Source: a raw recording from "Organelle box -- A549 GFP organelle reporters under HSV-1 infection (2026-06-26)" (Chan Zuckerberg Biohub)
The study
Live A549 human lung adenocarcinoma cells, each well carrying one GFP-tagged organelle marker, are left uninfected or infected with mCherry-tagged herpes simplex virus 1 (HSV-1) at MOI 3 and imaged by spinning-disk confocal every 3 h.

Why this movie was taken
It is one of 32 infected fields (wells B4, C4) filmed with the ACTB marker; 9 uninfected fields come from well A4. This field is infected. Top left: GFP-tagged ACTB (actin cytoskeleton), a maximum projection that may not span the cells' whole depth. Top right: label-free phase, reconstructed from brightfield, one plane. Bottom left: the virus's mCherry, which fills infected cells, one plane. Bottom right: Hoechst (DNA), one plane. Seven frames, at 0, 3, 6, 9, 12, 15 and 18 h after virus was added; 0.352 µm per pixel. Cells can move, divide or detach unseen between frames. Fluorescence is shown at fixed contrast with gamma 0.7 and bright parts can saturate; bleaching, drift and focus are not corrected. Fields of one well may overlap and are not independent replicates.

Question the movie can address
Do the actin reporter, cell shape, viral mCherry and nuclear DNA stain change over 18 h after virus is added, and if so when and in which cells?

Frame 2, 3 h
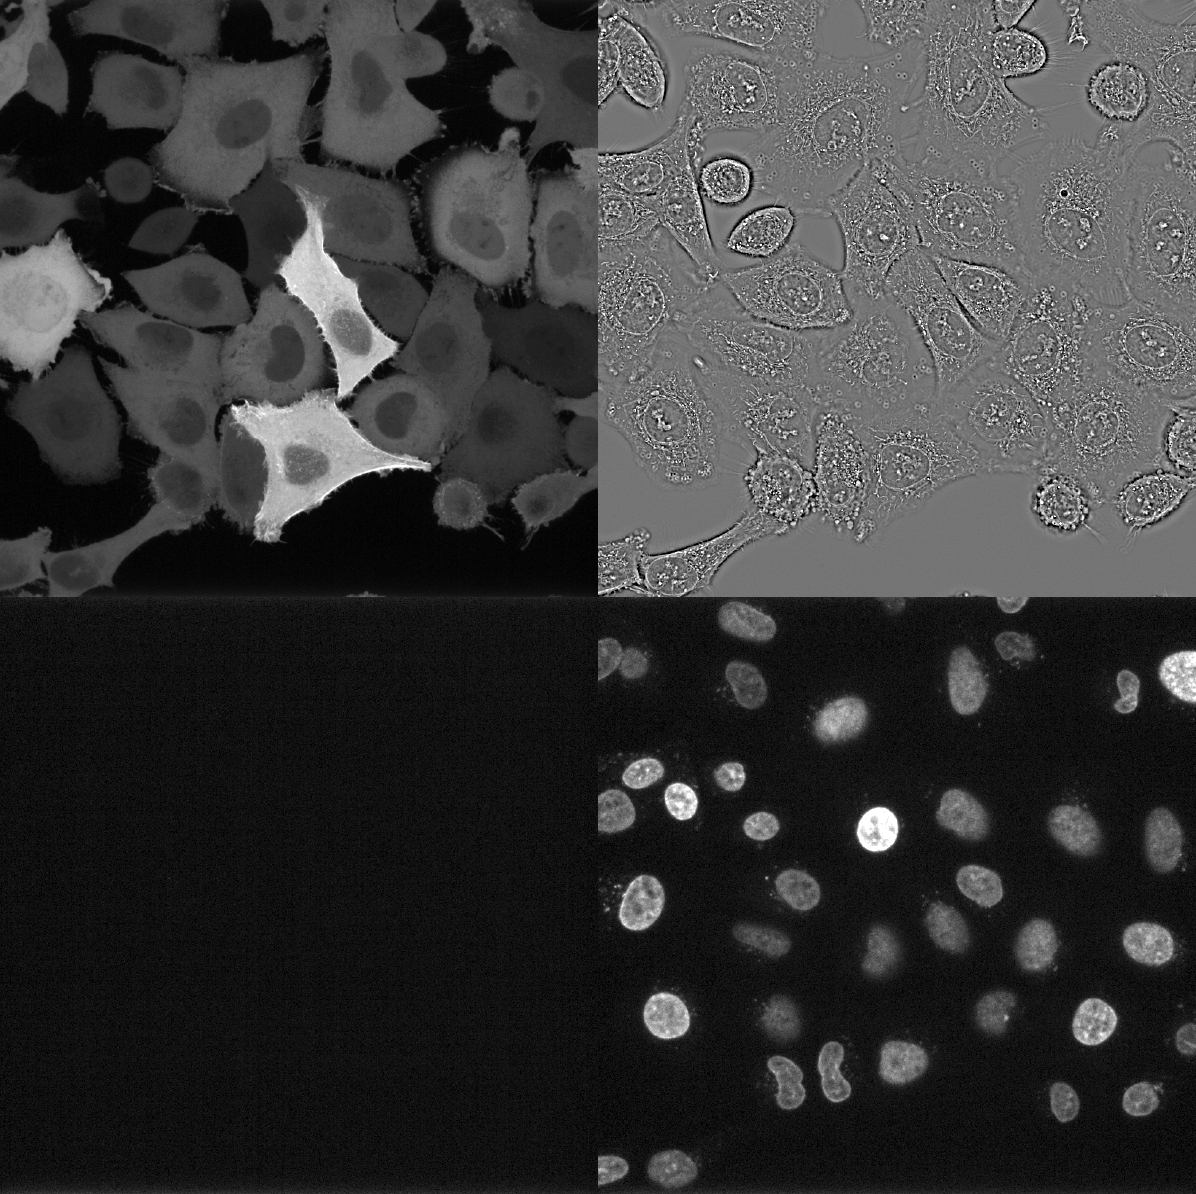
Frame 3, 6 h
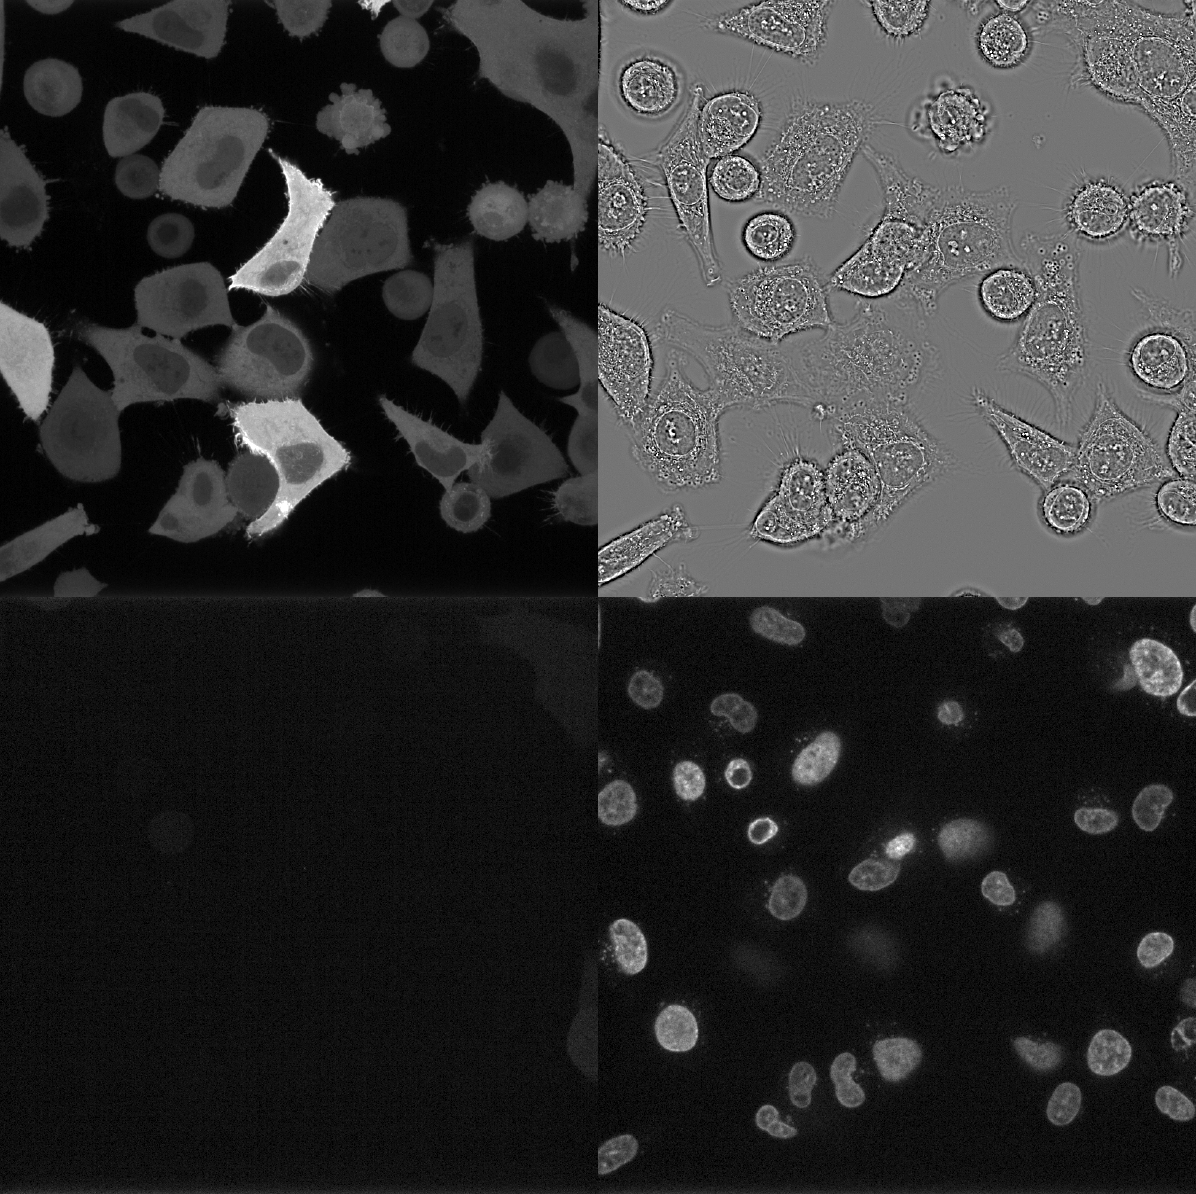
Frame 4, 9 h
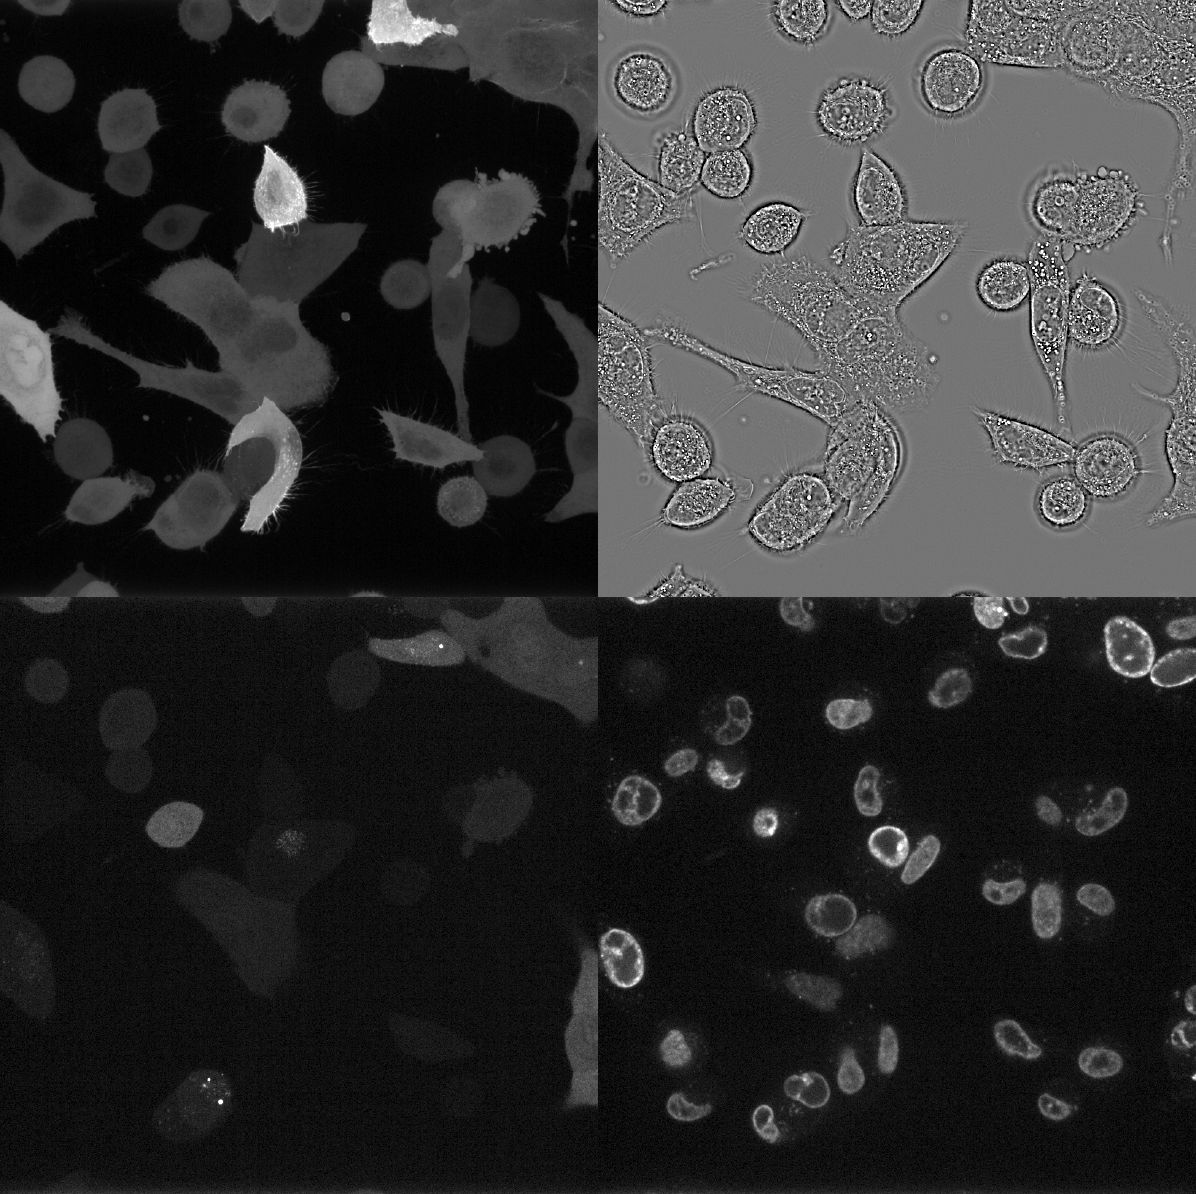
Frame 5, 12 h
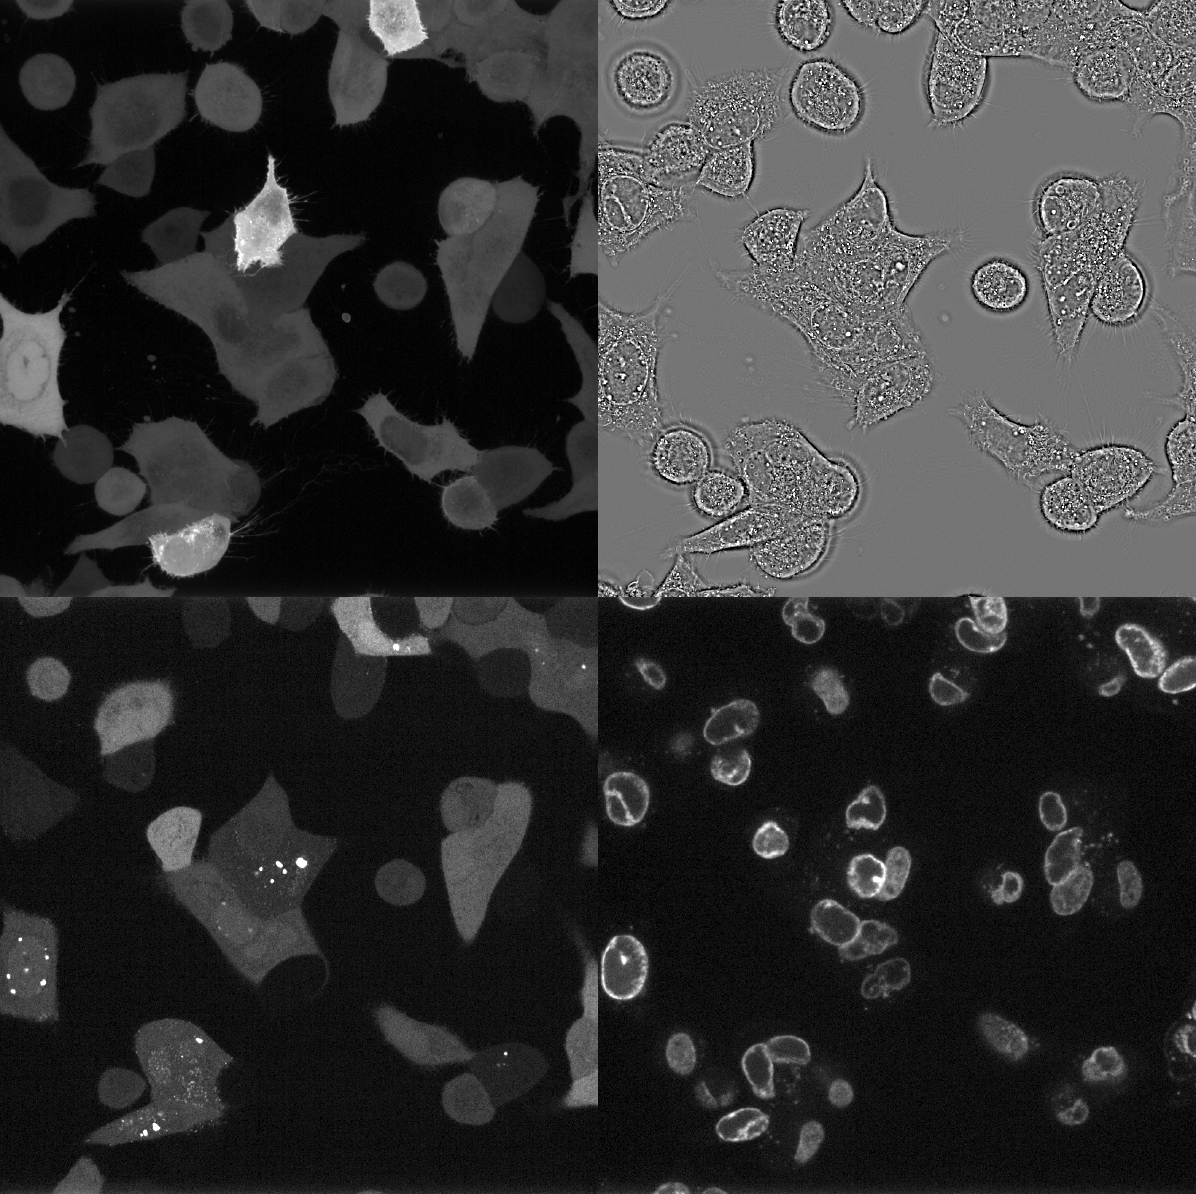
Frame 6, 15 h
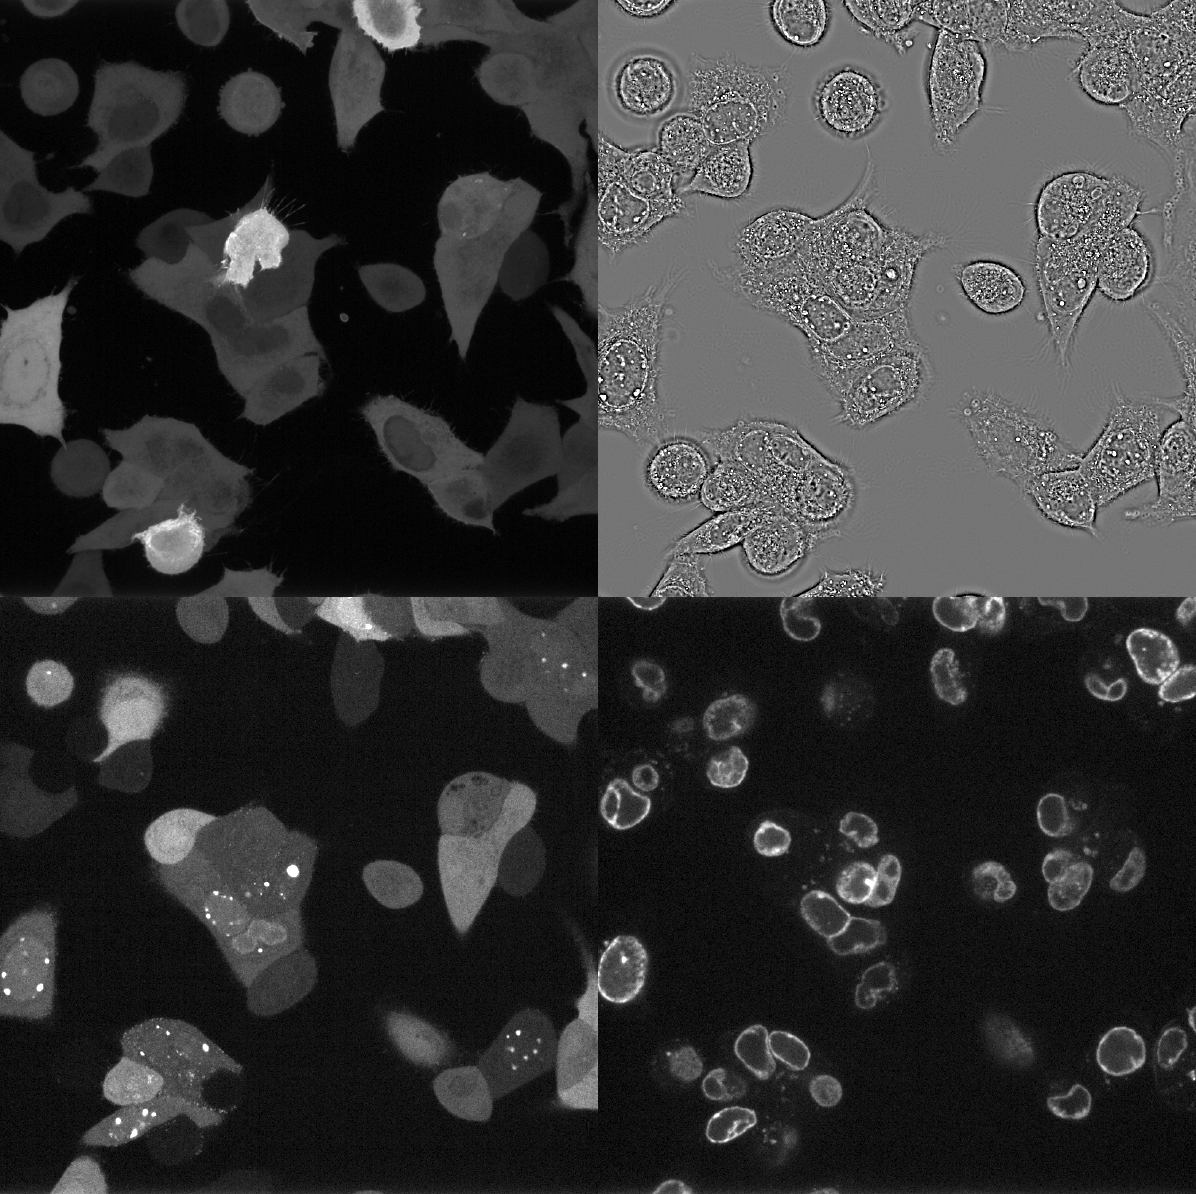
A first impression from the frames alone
Infected cells round up early, then some respread while viral expression climbs. Seen: spread cells draw in by 3 h, when no mCherry is detectable. Measured cell cover falls from 73% at 3 h to 45% at 6 h and 40% at 9 h. Several round cells then flatten or become lens-shaped between 12 and 18 h while their mCherry rises. Known: HSV-1 cytopathic rounding is usually treated as progressive, and viral entry and early proteins can alter actin and adhesion signalling. Inference: an early contraction, from entry, early genes or the inoculum, is later released or counteracted although infection continues. This would separate an early adhesion response from late cytopathic damage. Three uninfected fields from one other well spread instead, and two other infected fields contract similarly. A transient medium, temperature or inoculum effect is not excluded.

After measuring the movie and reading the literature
Herpes-infected cells round up; some flatten again
After herpes simplex virus is added, lung cells shrink and many become balls within about 6-9 hours, mostly before the viral marker is visible; some of the same cells later flatten partly while the marker brightens, but others stay round and a few flat ones round up late.

Two limits first. No mock or inactivated inoculum exists here, so virus and inoculum cannot be separated. And an automatic test of net respreading, free of hand-picking, did not support it: of six isolated objects followed from 9 to 18 h, one left the round state, three stayed round and two entered it.

The contraction is firm. In the main field cover is 0.75 at 0 h, 0.78 at 3 h, 0.46 at 6 h and 0.40 at 9 h; rough nuclei counts hold at 37-42, so cells shrink more than they leave. Median mCherry is still at background at 6 h. All four infected fields opened contract, from two wells; neither of two uninfected fields, from one well, does.

What follows is mixed. Some of the same cells plainly flatten: the upper-left cell goes from a 423 um2 ball at 9 h to 807 um2 at 18 h as its central mCherry rises from 33 to 198, and the lower-right cell spreads by eye. The isolated cell only becomes a lens. Of 25 hand-picked round cells in four fields, 17 left the round state and 8 did not, five of those strongly mCherry-positive. In the other direction, at least 3 of 18 hand-picked non-round cells became round by 18 h. Cover regains 2-5 points and slips again at 18 h in three of four fields; area per nucleus falls in one. Dark-rim area in phase eases slightly in four of four. So individual respreading is seen; a general release is not shown.

The reader's reading, an early adhesion response later counteracted, remains possible. Nothing here measures adhesion, actin contractility or viral genes, and I found no cell-by-cell link between mCherry onset and respreading.

Could the image processing do this? GFP is a maximum projection that may not span the cell and 0 h shows dark haloes from defocus, which affects absolute area. But single-plane phase shows the same rounding and flattening, contrast is fixed, and four GFP thresholds agree. Thin edges may be missed, and 3 h gaps hide fast changes. Identity before 9 h is uncertain for many cells.

Nearest in print is vaccinia, which contracts HeLa cells and lets them respread (PMC5425256). The HSV-1 papers opened report rounding or later cytopathic change, without respreading in passages read. What is left as new is descriptive. Mock and UV-inactivated inoculum, imaged every few minutes with every cell tracked, would decide.

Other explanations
1. Inoculum, medium or temperature effect that wears off (20-25%): for, no mock control, round cells without mCherry (C4_3 L to 18 h; main H to 15 h). Against, main cover unchanged at 3 h and lowest at 9 h.
2. Selection and two-way fluctuation: cells chosen because they are round can only become less round. Partly upheld by the reverse cases; it weakens a net release but not the fact that individual cells respread.
3. Newcomers: unlikely for A, C, E and O, which shift by no more than about 10 um between 9 and 18 h; possible in clusters and before 9 h, when cells move far.
4. Mitotic rounding: under 5%; widespread and lasting hours.
5. Phototoxicity or Hoechst: disfavoured, 0 of 2 uninfected fields contract.
6. Neighbour pulling or fusion: plausible for clusters and pairs (E, I, K); C changes while isolated.
7. Focus, projection or threshold: see full report; not sufficient.

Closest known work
Nearest, passages opened: PMC5425256, vaccinia in HeLa: contraction maximal near 3 h 40 min, then infected cells 'begin to respread', tied to viral F11. Same: early contraction then respreading. Differs: poxvirus, HeLa, faster, measured across a population, mechanism known. PMC7948757, passages opened: HSV-1 in HFF; cells start to round when late gC appears and are rounded and blebbing at the last stage; no respreading in passages read. PMC6249643, passages opened: HSV-1-GFP in HeLa, MOI 10, sampled at 0 and 8-16 h; CPE from 8-10 h; no HSV volume oscillation; no respreading in passages read. PMC5676043, passages opened: HSV-1 single-cell time-lapse; nothing similar in passages read. PMC5686157, abstract only: MCMV M25 and rounding. Left as new: partial respreading of some HSV-1-infected A549 cells after early rounding, as a description only.

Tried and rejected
MCherry timing: 16 cells with both events; lags mostly 0-1 frame, one at -2; Spearman 0.22, p=0.41; permutation p=0.69. No cell-by-cell coupling shown. mCherry is not required: W and Y left the round state at mCherry 18 and 23. One input error in a check: cells A3 and H were given nearly the same 6 h position, so one of those two 6 h values is a duplicate; it does not alter their onset or score, but neither is traced before 9 h. Uninfected cells are not free of all change: one round object at 9 h in A4_1 under the first blob count, and occasional bright-rimmed cells in A4_5. The blob count was rejected: it found none at 3 h in the main field, where round cells are visible. The isolated-object test finds real round cells but tracks too few to settle the net direction. Failed watershed outlines (E and I at 15 h, M at 15-18 h, H at 9-12 h, B at 3 h, others touching neighbours) were discarded. A sixth movie could not be opened.

